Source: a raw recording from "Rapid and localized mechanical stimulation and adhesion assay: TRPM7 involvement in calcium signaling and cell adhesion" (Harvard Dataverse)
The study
The authors vibrate the gel beside human umbilical vein endothelial cells (HUVECs) with a glass probe and measure intracellular calcium. One series varies the gel coating; the other compares siRNA against the ion channel TRPM7 with non-targeting siRNA.

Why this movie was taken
It is one of many single-field recordings, here from the non-targeting siRNA control (electroporated 2 days earlier), on fibronectin-coated 20 kPa polyacrylamide at 37 °C. Left: DIC. Right: same field, YPet/ECFP ratio of the Cameleon FRET sensor (higher = more calcium), log colour scale: blue ≤1.5, cyan 2.0, green 2.7, yellow 3.7, red ≥5. Brightness follows sensor fluorescence; colour in dim areas is unreliable. 40x widefield; about 0.4 µm per pixel (inferred). 20 unevenly spaced frames, 0-423 s: every 30 s for frames 1-5, 6-10 s apart from frame 6 (210 s) to frame 16 (303 s), then every 30 s. The stimulus (about 207 Hz, probe about 6 µm from the cell edge per the paper) fell in the pause between frames 5 and 6 (120-210 s); it is not filmed and the probe position is not logged. Fluorescence was smoothed and background-subtracted, without bleach or drift correction.

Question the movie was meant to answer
Does the calcium ratio differ before and after the vibration in this control condition and, if so, where, by how much and for how long?

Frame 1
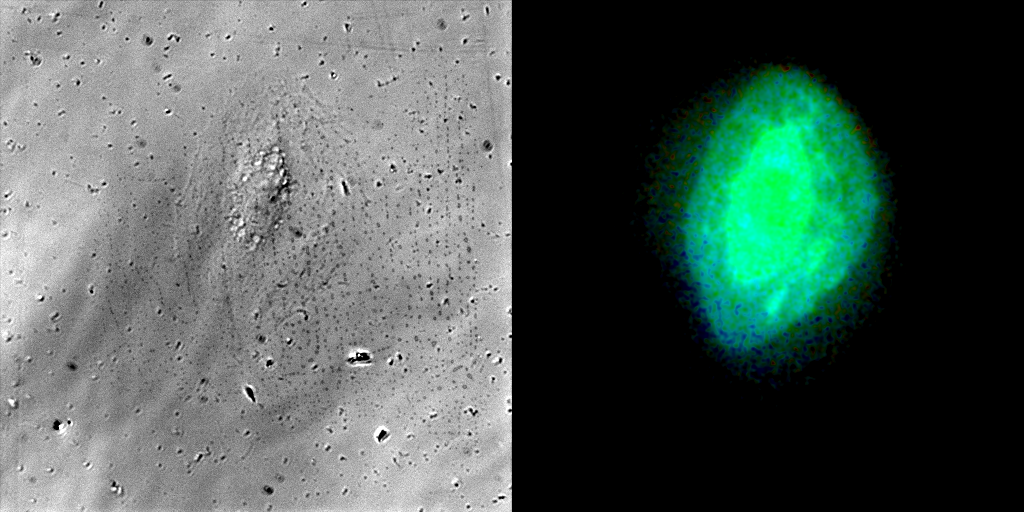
This is a single endothelial cell at rest, presumably holding cytosolic calcium low against a steep inward gradient. Pumps in the plasma membrane and ER extrude or store the ion, while channels stand mostly closed. The cell is thinly spread, without a visible neighbour, so any response should be its own rather than relayed through cell contacts. Large refractile granules, probably vesicles or vacuoles, crowd the thicker centre, and the margins are so thin that DIC barely resolves them.

From other work, integrins grip fibronectin and link it to contractile actin, so gel movement can pull on adhesions and open mechanosensitive channels. In HUVECs vibrated on gels, calcium entry is then amplified by ER release (PMC3203865). TRPM7 is the candidate channel here; non-targeting siRNA should leave it expressed, so this cell shows the intact response against which knockdown is compared.

Cameleon reports a ratio of roughly 2.4 over the probable nucleus, 2.3 in the cytoplasm around it and 2.1-2.3 toward the periphery, lowest at the end with the bright streak, with no hotspot suggesting a local calcium event. The central excess may reflect real calcium differences, but cell thickness and background subtraction could also produce it, and the dim rim is unreliable. One frame cannot establish stability.

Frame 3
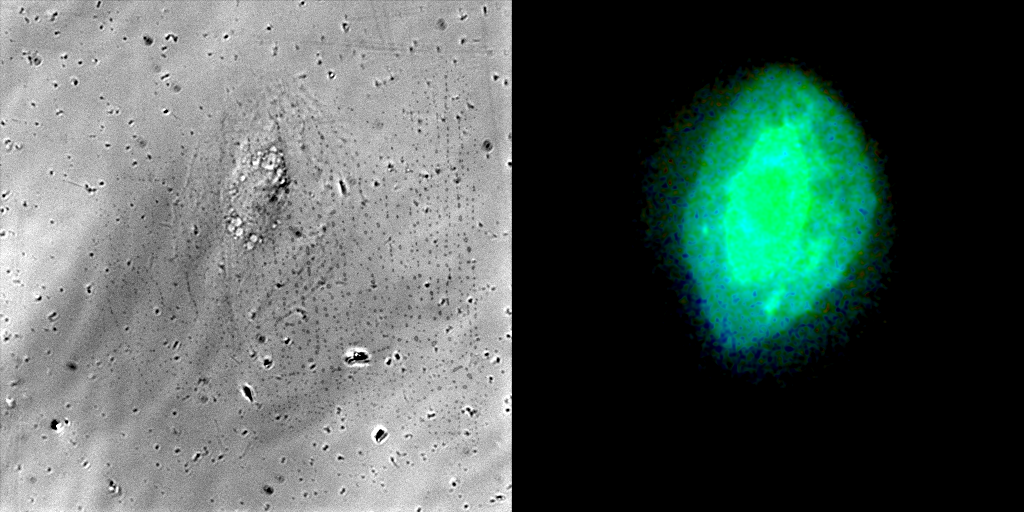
The unstimulated cell keeps its calcium close to level, so influx and leak still appear nearly balanced by pumping. Cameleon reads about 2.4 over the probable nucleus and 2.25-2.3 around it. By the current frame it has dropped 2-3% across the whole cell, a larger step than the one before it. The fall is uniform, with no wave or local burst, so it may be a small relaxation in resting calcium or an optical fluctuation; two intervals cannot say which. By the stated 30 s schedule this third frame falls at about 60 s, not 45 s, and sampling this sparse could miss brief transients.

The highest ratio stays in an oval that matches the smoother area among the granules, probably the nucleus. Its persistence suggests a compartment or sensor-environment difference rather than calcium release. The bright streak toward one end of the cell keeps a ratio like its surroundings, so it probably marks more sensor or thicker cytoplasm.

The granules around the nucleus look different from the first frame, but particles lying on the gel changed just as much and the large granules kept their places, so focus is a likelier cause than organelle traffic. The cell outline shows no sign of retraction or spreading.

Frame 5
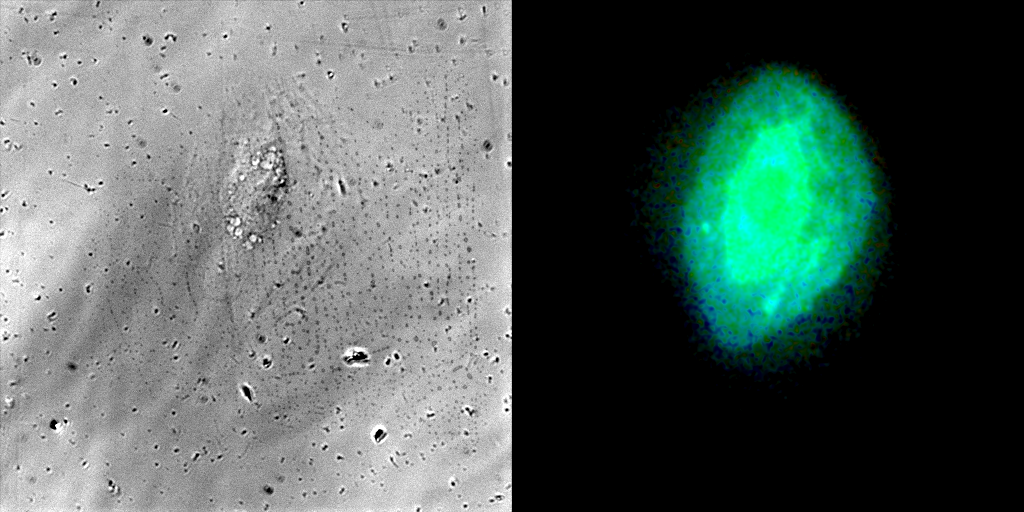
The endothelial cell is at a steady resting calcium level, with leak and pumping apparently balanced. Cameleon holds near 2.36 over the probable nucleus and 2.25 around it, and the last three frames agree to within about 0.2%. By the stated schedule this fifth frame falls at 120 s, the last before vibration. The five samples span about 2.5%, because the first two sit slightly higher, so later changes must be judged against that range. Large spontaneous oscillations lasting tens of seconds would probably have shown, though briefer spikes could fall between frames.

The probable nucleus keeps its slightly higher ratio, which still favours a fixed compartment or sensor difference over calcium release. A small bright spot at the cell's flank stays nearly in place with a ratio like its surroundings, so it is probably concentrated sensor rather than a channel microdomain.

The large perinuclear granules hold their arrangement. The spread outline shows no contraction, so the cell enters stimulation quiescent and still attached.

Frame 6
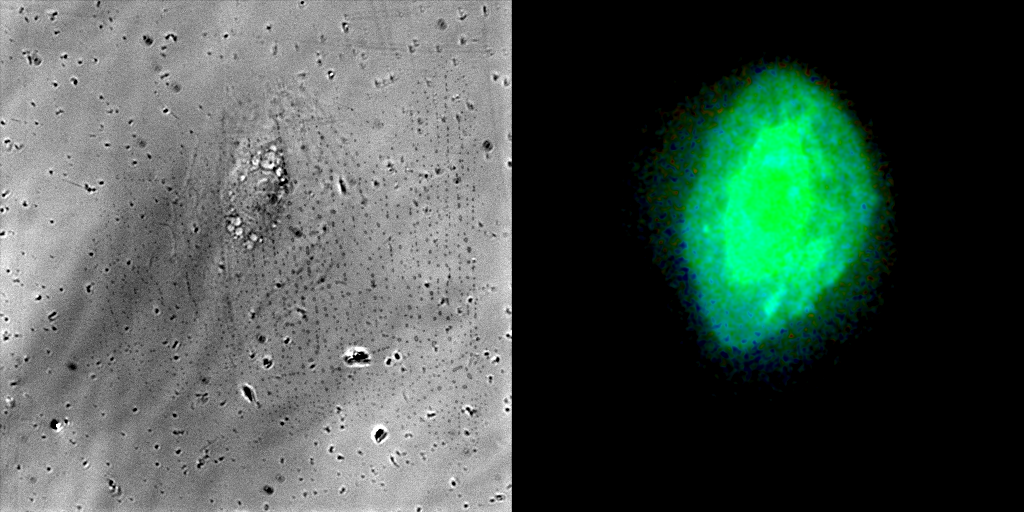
The endothelial cell now holds more free calcium than in any baseline frame, so entry or ER release appears to have outpaced pumping during or after vibration. By the stated schedule this sixth frame falls at 210 s, the first after the stimulus. Cameleon has risen about 5% since the last baseline frame, roughly twice the baseline spread, to about 2.5 over the probable nucleus and 2.2-2.4 across the surrounding cytoplasm.

Particles on the gel a short way beyond the streak end have been rearranged during the pause, so the probe probably touched down there. The rise is nevertheless nearly equal from that end to the far one, with no hotspot or gradient marking an entry site. In HUVECs vibrated on gels, stretch-activated entry alone tends to stay near the probe, while a cell-wide rise needs PLC and ER calcium release (PMC3203865); a spread signal here is compatible with such relay, or with local entry that had already equalised. This may be the tail of a larger transient lost in the 90 s gap, a small sustained rise or a spontaneous fluctuation; a focus shift or unequal bleaching could also contribute. TRPM7 involvement cannot be judged from this control alone.

The cell stays spread, with its large perinuclear granules largely in place, so it shows no obvious detachment or contraction.

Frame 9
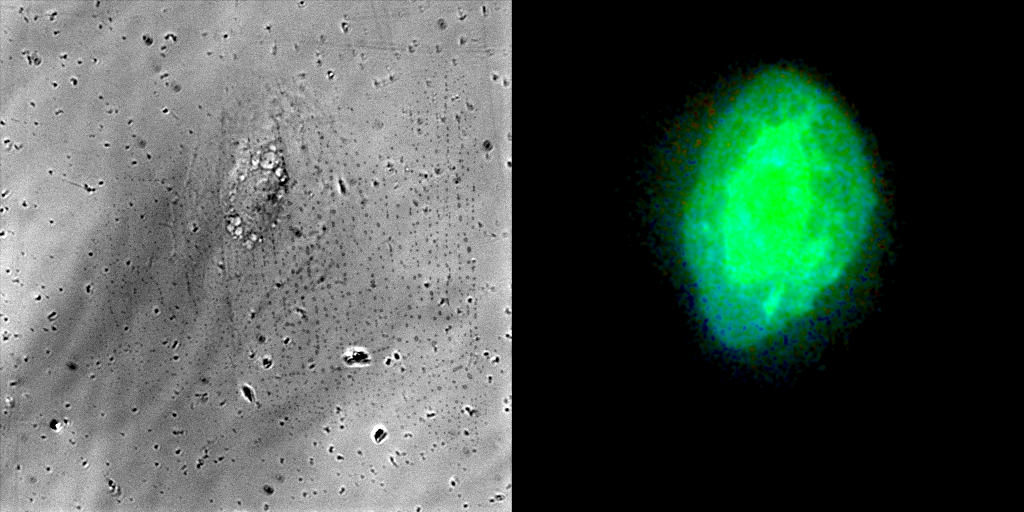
The endothelial cell's calcium climbs slightly further and then levels off, as if entry or ER release still outran removal briefly before the two came into balance. By the stated schedule the ninth frame falls at 233 s, 23 s after the sixth. Cameleon rises another 1-2% by the seventh frame and then holds about 6% above the baseline mean, near 2.57 over the probable nucleus and 2.4 in the cytoplasm around it. The streak end rises too, by about 5%, and reads lower, near 2.2, mainly because it started lower.

A level that is still climbing makes the tail of a fast-decaying transient less likely; the cell is near a local maximum about 20 s after imaging resumed. Continued channel activity, ER release, store-operated entry or slowed extrusion could each maintain it; these frames cannot separate them. Focus or an unequal change in YPet and ECFP could also hold the ratio up, although the DIC focus looks steady here.

The rise is cell-wide, with no wave or entry hotspot. The perinuclear granules and spread shape hold, so it brings no visible contraction.

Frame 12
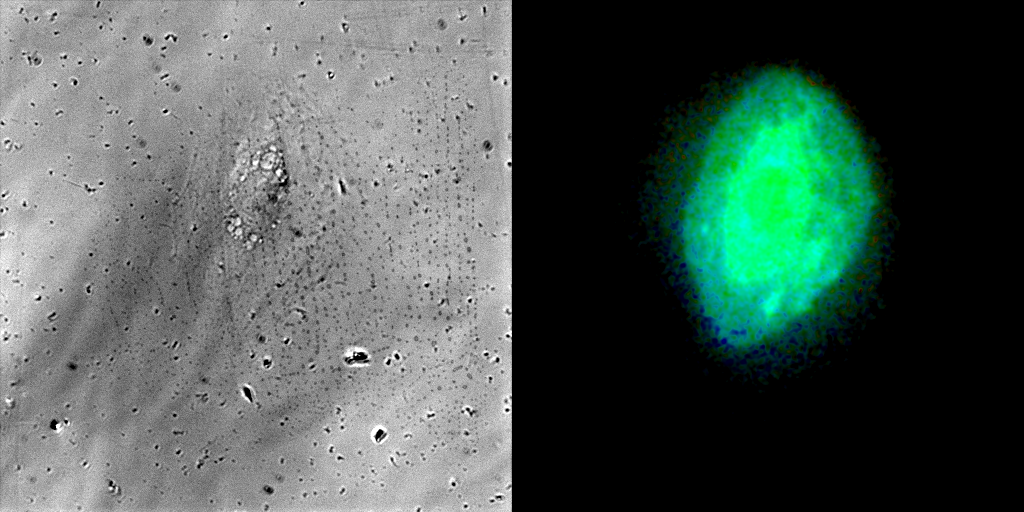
The endothelial cell is now bringing calcium back down, as if pumping and ER uptake exceed entry and release. The decline runs through all three frames: Cameleon goes from about 6% above the baseline mean to 5%, 4% and then 1-2% by the twelfth, with the cytoplasm around the probable nucleus falling from about 2.43 to 2.32. More than half of the rise is gone by this frame, at 263 s on the stated schedule and nearly a minute after the sixth.

The drop is cell-wide, without a retreating wave, which fits removal across the whole membrane and ER. The probable nucleus falls in step, from about 2.58 to 2.46, and stays 5-6% above the cytoplasm throughout. That fits rapid exchange through nuclear pores, as in other cells where nuclear and cytosolic calcium track each other closely (PMC8467696), with a fixed sensor or thickness offset on top.

The largest step, into the twelfth frame, coincides with a slight shift of the view, so focus may exaggerate it, but the decline had already begun. The elevation therefore looks temporary rather than a new set point. The granules and spread shape remain unchanged.

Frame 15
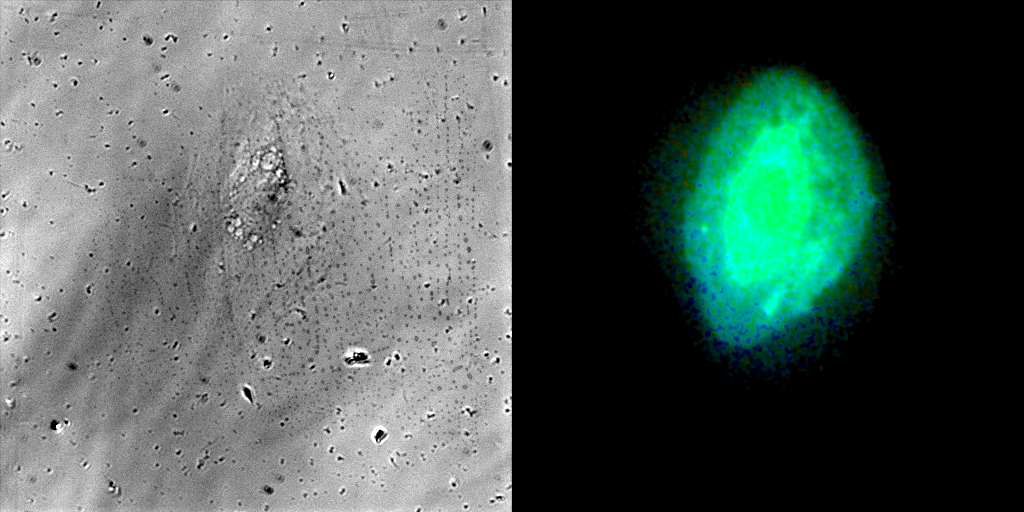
The endothelial cell finishes clearing the extra calcium, as removal continues to exceed entry and release until the resting balance returns. Cameleon steps down through all three frames, from about 1.4% above the baseline mean to slightly below it, reaching 2.25 in the cytoplasm around the probable nucleus and 2.07-2.3 further out. By the stated schedule this fifteenth frame falls at 293 s, about 83 s after the sixth. A gradual fall from the maximum, lasting about a minute, is what pump-driven recovery from a small transient would look like, and it argues against a new set point.

The probable nucleus falls with the rest of the cell, from about 2.45 to 2.37, and keeps the same 5-6% excess. It does not lag, so its higher reading is better explained by a fixed offset than by slow clearance through its pores.

No second rise, wave or hotspot appears. The perinuclear granules keep their arrangement, and the cell stays spread without visible contraction.

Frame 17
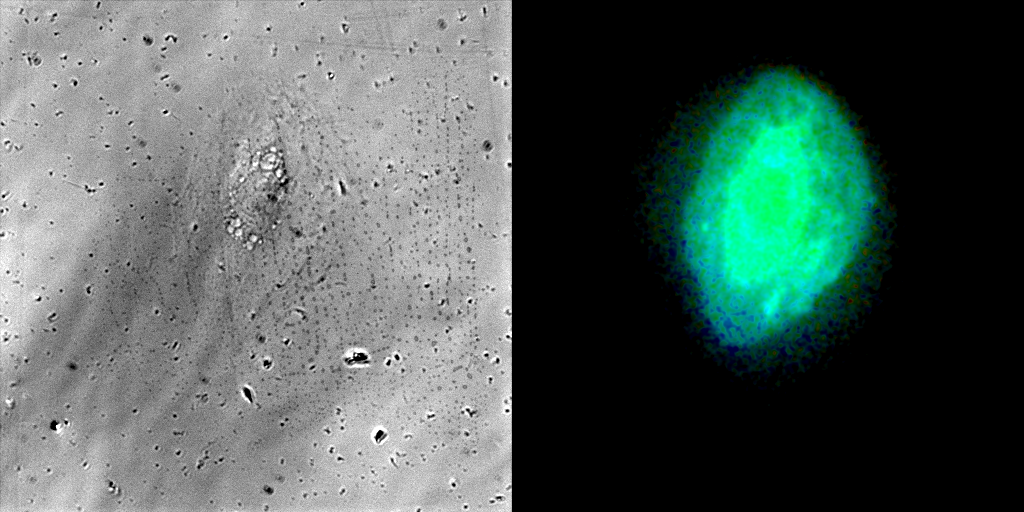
The endothelial cell has settled at its pre-stimulus calcium level, with entry and leak again roughly matched by extrusion and ER uptake. By the stated schedule this seventeenth frame falls at 333 s, about two minutes after the sixth. Cameleon changes by less than 1% across these frames, ending near 2.25 in the cytoplasm around the probable nucleus and about 2.1-2.2 further out, around the level of the last three frames before vibration. There is no sign of a second calcium event.

The steep recovery has flattened, and the probable nucleus holds near 2.37-2.39 with its usual excess over the cytoplasm. A return to a plateau argues against steady bleaching as the main cause of the earlier fall, though a very slow downward drift may remain.

The perinuclear granules and spread outline show no contraction or detachment.

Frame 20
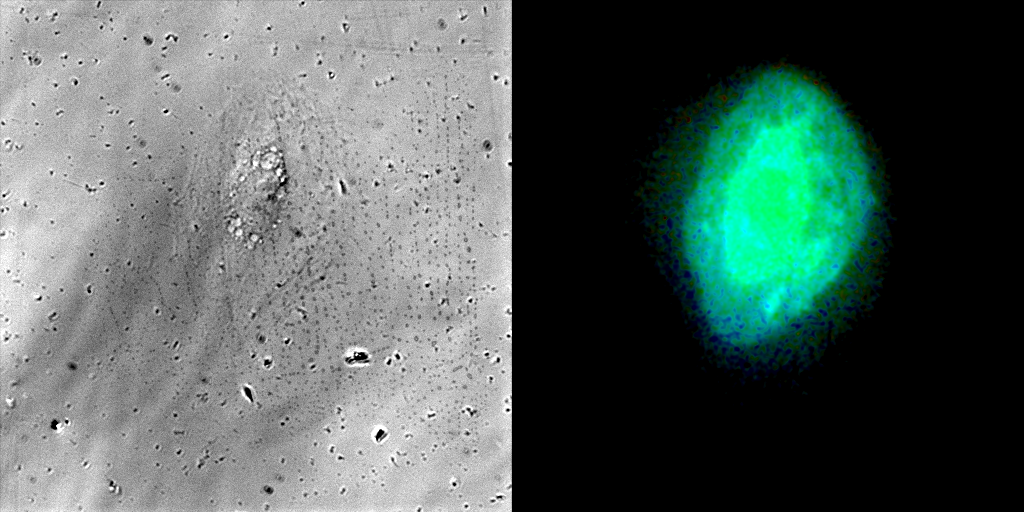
The endothelial cell stays near its resting calcium set point to the end, with extrusion and ER uptake again matching entry and leak. Cameleon ends near 2.36 over the probable nucleus, 2.24 around it and about 2.1-2.2 further out, 1-2% below the baseline mean. By the stated schedule this is the twentieth frame, about 210 s after imaging resumed.

The ratio lifts by nearly 3% across the whole cell in the nineteenth frame and mostly falls back in the twentieth. One frame at this spacing cannot distinguish a small spontaneous calcium fluctuation from an optical one, and no wave or hotspot helps. It shows how far the ratio can move without a stimulus in progress. The post-vibration rise was about twice as large, spanned several closely spaced frames and decayed gradually, so it stands apart from this flicker, though not by a wide margin.

The cell thus shows a small, diffuse elevation of roughly 0.14-0.17 ratio units, or 6-7%, half gone about 50 s after the sixth frame and fully gone within about 85 s. A larger peak could have passed unseen during the pause. The nuclear excess remains, supporting a fixed offset, and the unchanged spread shape and granules show no visible damage or contraction.

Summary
This endothelial cell keeps cytosolic calcium low by balancing leak and channel entry against plasma-membrane extrusion and ER uptake. From 0 to 120 s (schedule times) it rested: Cameleon read about 2.4 over the probable nucleus, 2.25-2.3 around it and 2.1-2.3 further out, drifting within about 2.5%. Vibration fell in the unfilmed pause. At 210 s calcium was about 4% above the baseline mean throughout the cell. It climbed to about 6% by 216-233 s, near 2.57 over the probable nucleus and 2.4 around it, then declined from 243 s and reached baseline by about 293 s. It stayed there to 423 s apart from one cell-wide lift of nearly 3% at 393 s.

In other work on vibrated HUVECs, entry through stretch-activated channels triggers the response, and PLC and ER release spread it through the cell (PMC3203865). In stem cells pulled by laser tweezers, TRPM7 carries much of the entry (PMC4337650). That could explain a small cell-wide rise here, but no frame shows where calcium came from. The cell stayed spread, with no visible contraction or detachment.

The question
Yes, slightly. The ratio is higher after vibration (frames 6-11) than before (frames 1-5), by about 0.14 units at its maximum over the whole cell and 0.17 over the probable nucleus, or 6-7%. Where: everywhere, with no hotspot or wave, by about 5% at the streak end and 7% at the opposite end. How long: half gone about 50 s after imaging resumed and fully gone by about 85 s.

The pause hides its onset, any larger peak and its full duration. The rise exceeds the baseline range and is about twice the lift at 393 s, but it is under the 10% change that an earlier study of this system required to count a cell as responding (PMC3203865), and focus may contribute. Other non-targeting control cells varied: one rose locally at an edge and recovered in under 30 s, one rose cell-wide by more than 10% after each of two stimuli but also rose once before any, and one did not respond. One cell without a sham cannot establish that vibration caused the rise or that TRPM7 was involved.

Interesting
1. The probable nucleus reads 5-6% above the surrounding cytoplasm throughout, and rises and falls in step with it. A fixed difference in sensor environment or thickness fits better than slow nuclear clearance, since nuclear and cytosolic calcium normally track closely (PMC8467696). I am confident of the pattern, less of its cause. A nuclear stain, ionomycin/EGTA calibration in each compartment and a calcium-insensitive sensor would test it.

2. The rise is not largest near the probable probe site. Particles on the gel beyond the streak end were rearranged during the pause, yet that end rose slightly less than the rest, unlike the control cell with an edge-localised rise. ER relay, or equalisation before filming resumed, could explain this. Confidence in the pattern is moderate, because the streak end is dim. Filming through the stimulus, with and without thapsigargin, would separate the two.

3. Resting calcium may fluctuate by itself: the ratio drops 2-3% between 30 and 60 s and lifts by nearly 3% at 393 s, cell-wide each time. Small spontaneous release or optical fluctuation could do this. Confidence is low. Faster sampling, sham probe contact and calcium-free medium would show how much of the post-vibration rise is spontaneous.

